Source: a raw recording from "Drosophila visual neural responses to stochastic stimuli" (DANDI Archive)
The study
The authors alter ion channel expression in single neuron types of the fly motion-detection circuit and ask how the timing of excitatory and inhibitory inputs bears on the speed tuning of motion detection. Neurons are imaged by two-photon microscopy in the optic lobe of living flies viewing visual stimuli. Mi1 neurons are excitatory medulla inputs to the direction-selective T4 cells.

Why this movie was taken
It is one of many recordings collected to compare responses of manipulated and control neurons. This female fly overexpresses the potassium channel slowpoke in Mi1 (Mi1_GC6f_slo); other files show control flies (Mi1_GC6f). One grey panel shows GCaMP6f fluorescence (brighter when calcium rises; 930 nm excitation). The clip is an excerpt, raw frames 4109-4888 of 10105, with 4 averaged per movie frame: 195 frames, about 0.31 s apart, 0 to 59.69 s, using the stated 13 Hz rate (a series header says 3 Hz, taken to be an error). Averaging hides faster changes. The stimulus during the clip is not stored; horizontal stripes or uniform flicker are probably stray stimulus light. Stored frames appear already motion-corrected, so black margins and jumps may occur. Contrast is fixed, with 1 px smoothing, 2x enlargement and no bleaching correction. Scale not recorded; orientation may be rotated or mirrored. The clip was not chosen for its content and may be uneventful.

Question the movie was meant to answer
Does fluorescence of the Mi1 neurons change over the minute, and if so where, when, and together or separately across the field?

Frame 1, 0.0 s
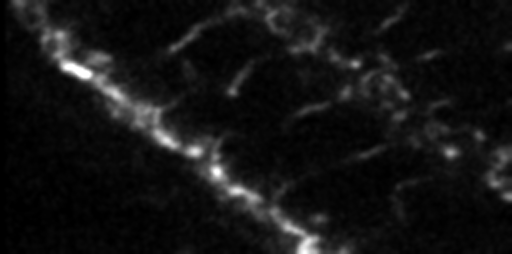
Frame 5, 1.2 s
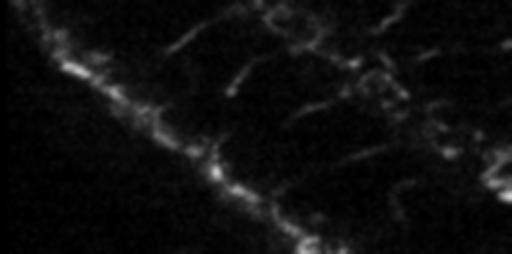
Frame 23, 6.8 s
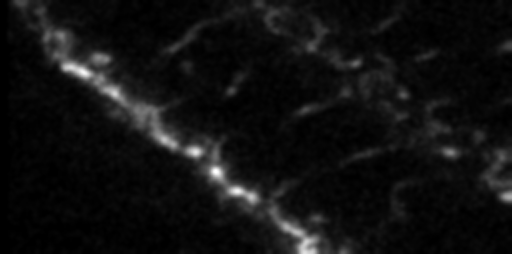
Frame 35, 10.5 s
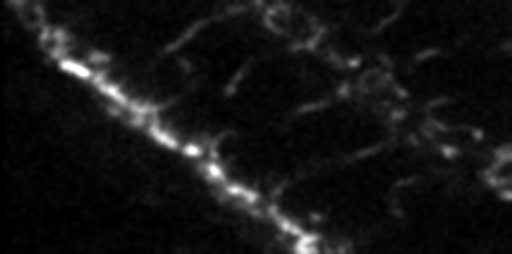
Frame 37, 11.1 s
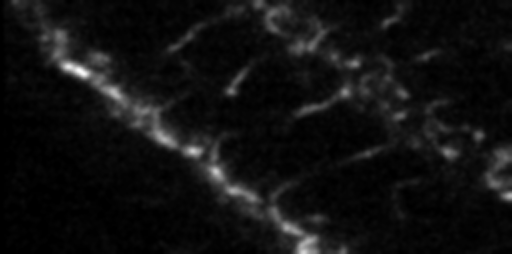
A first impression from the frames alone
One short process runs nearly opposite to the terminals over whole cycles. Seen in frames: the process is reduced to a faint stub in many terminal-high frames (6.8, 8.3, 10.5, 16.6, 16.9, 18.5, 20.3, 28.9, 30.5, 36.3, 46.5, 49.2, 56.3 s). It is clearer, often with a bright tip, around and after terminal falls (11.1-11.7, 21.2, 25.5, 31.4-32.3, 40.9-42.5, 51.1-52.6 s). The notes describe flares at the falls but not this near-sustained inverse relation. Exceptions are 0.0, 40.6, 47.7 and 59.7 s, when it is clear while terminals are bright. Inference: the tissue may take two focal positions, one per light state, so part of the terminal contrast could be mechanical. Alternatively the process may belong to an off-target or OFF-responding cell, or calcium here may be inverted relative to M10.

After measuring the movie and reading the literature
A fibre's apparent inverse signal is not real
A short nerve fibre that seemed to dim whenever its neighbours' endings brightened in fact has the same average brightness in both states; it flares briefly as the endings switch off, which made selected still pictures look opposite.

The test the reader asked for first, a raw 13 Hz trace with stored motion offsets and a red marker, could not be run. At the 0.31 s averages available, the claimed inverse relation is not there.

A short oblique neurite between the bright proximal terminal band and the presumed M5 layer seemed to dim when the terminals were bright. A sustained inversion would have suggested a focus shift, an OFF cell, or opposite calcium in two parts of Mi1.

The terminals do cycle cleanly. The process averages 440 in high frames and 450 in low frames, r +0.02, for all six ROI widths. Comparing plateaus only, low exceeds high in 2 of 5 cycles. Per-cycle correlations run from -0.36 to +0.11. Against this reading, whole low blocks are brighter in 4 of 5 cycles with one tie (p 0.06), but that bias comes with the flare. The listed frames were selected: other low frames average only 402 against 630 for the 'clear' list.

What is seen is a transient. At 5 of 5 testable terminal falls the process rises above both neighbouring plateaus, then fades, and is dimmest near the next rise. A fixed quarter-cycle lag is not established (p 0.09). The flare is not peculiar to this process: it recurs at all five falls in 2 of 8 neurites, this one included, and in 3 of 4 M5 patches. The reader's notes already had flares at the falls.

Its cause is untested. Width and residual motion do not follow the light state, while the same fit detects a neighbour's terminal-locked change; small z movement remains possible. An OFF identity is disfavoured: within high blocks the process follows stray light with positive sign (r +0.46, best-lag p below 1/175), though an unexplained negative value at lag -1 and the indirect stimulus proxy limit this.

None of five other clips shows a comparable inverse process. At the crossing, 24% of labelled pixels flare here and 0-3.4% elsewhere; earlier late-plateau peaks and blurrier falls in other clips mean absence is not firmly shown. My first flare map was sensitive to alignment and is withdrawn for that comparison.

The source paper could not be read. The nearest opened work shows Mi1 calcium with a plateau during light and return to baseline at offset (PMC13211874). Only the fall-locked flare in some neurites of one clip is left, without a known stimulus or replicate. Averaging may smear it but would not produce or hide a five-second inversion; the stills did that through selection.

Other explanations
1. Two focal positions: about 0.07. Needed tests (red marker, z-stack, stored offsets) cannot be run. Available tests go against it: width 3.57 v 3.50 px hi/lo; lateral centre differs 0.5 enlarged px; residual shifts r with process at most 0.1. The same fit detects nA's terminal-locked change (506 v 359). Slightly for it: amplitude and width are weakly related (rho -0.14, p 0.05) and whole-field x shift correlates -0.19 with the band (-0.24 locally). Small z movement not excluded.

2. OFF-responding or off-target cell: about 0.04. Within high blocks the process follows stray light positively one frame later (r +0.46, 56 frames; circular-shift p below 1/175 for best lag), as do M5 patch d (+0.49) and nB (+0.33, p 0.04). Against: r -0.36 at lag -1 (p 0.07), which has no causal reading, and stray light is only a proxy for what this column saw. The test speaks to sign, not cell type.

3. Inverted calcium relative to terminals: under 0.03. Within-plateau r with the band +0.01 and -0.01, where nA gives +0.39 and +0.24.

4. Flare by chance: about 0.05. It occurs at 5 of 5 falls, circular p 0.01, with few cycles.

5. Stray light adding to the signal: unlikely; local background subtracted, and background peaks about two frames later.

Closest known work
Nearest: PMC13211874 (opened, passages): Mi1 GCaMP6f under full-field flashes shows an onset transient, a sustained plateau, and return to baseline at offset; receptive field with a fast ON and slow OFF subfield. Same: cell, indicator, and a plateau like our terminal band. Differs: no offset flare in neurites in the passages read; no slo. What is left as new: only a fall-locked flare in some distal neurites and M5 patches of one clip, cause unknown.
PMC6823504 (opened, passages): Mi1 at about 13 Hz with ArcLight or iGluSnFR under binary flicker. Same: cell, rate, stochastic stimulus type. Differs: voltage and glutamate kernels, not block transients.
PMC6079023 (opened, passages): Mi1 calcium in M8-10 falls during L1 activation; inversion there comes from the indicator. Differs: ex vivo, optogenetic.
PMC7485980 (opened): Mi1 mentioned only for expression.
PMC8371135 (not opened, search only): ON information in OFF-pathway inputs.

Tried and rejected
My first flare measure subtracts the mean of both plateaus, so it also responds to a step when misaligned: shifting the fall time raises it to 42-94% of pixels at -4 frames in four of the other clips, and to 6-33% in two. I therefore replaced it for the cross-movie comparison with 'above both plateaus' and for single falls with per-event counts; the 0-1.2% figures of a check should not be used. nA's earlier 16% was such a step (2 of 5 falls).

The 'quarter cycle late' wording is weakened (best-lag p 0.09). Also tried: ROI widths, no background subtraction, detrending; tip and shaft separately; width, centre, shift. A check failed on an index error and was rerun in a check. Hand-drawn neurites in other movies were partly misplaced and are not used. The right-edge arbor (ratio 0.87, r -0.15) is the strongest low-state structure but is inconsistent by plateau: low higher in 3 of 5 cycles, about equal in one, lower in one.

Data handling: one optical plane; four raw frames averaged, which can smear the flare by up to 0.31 s but cannot create or cancel a 5 s inversion; 195 frames (780 of 10105 raw) give only five testable falls; motion correction was already applied; 420 band pixels saturate at some time, which slightly flattens the terminal highs but not the process.

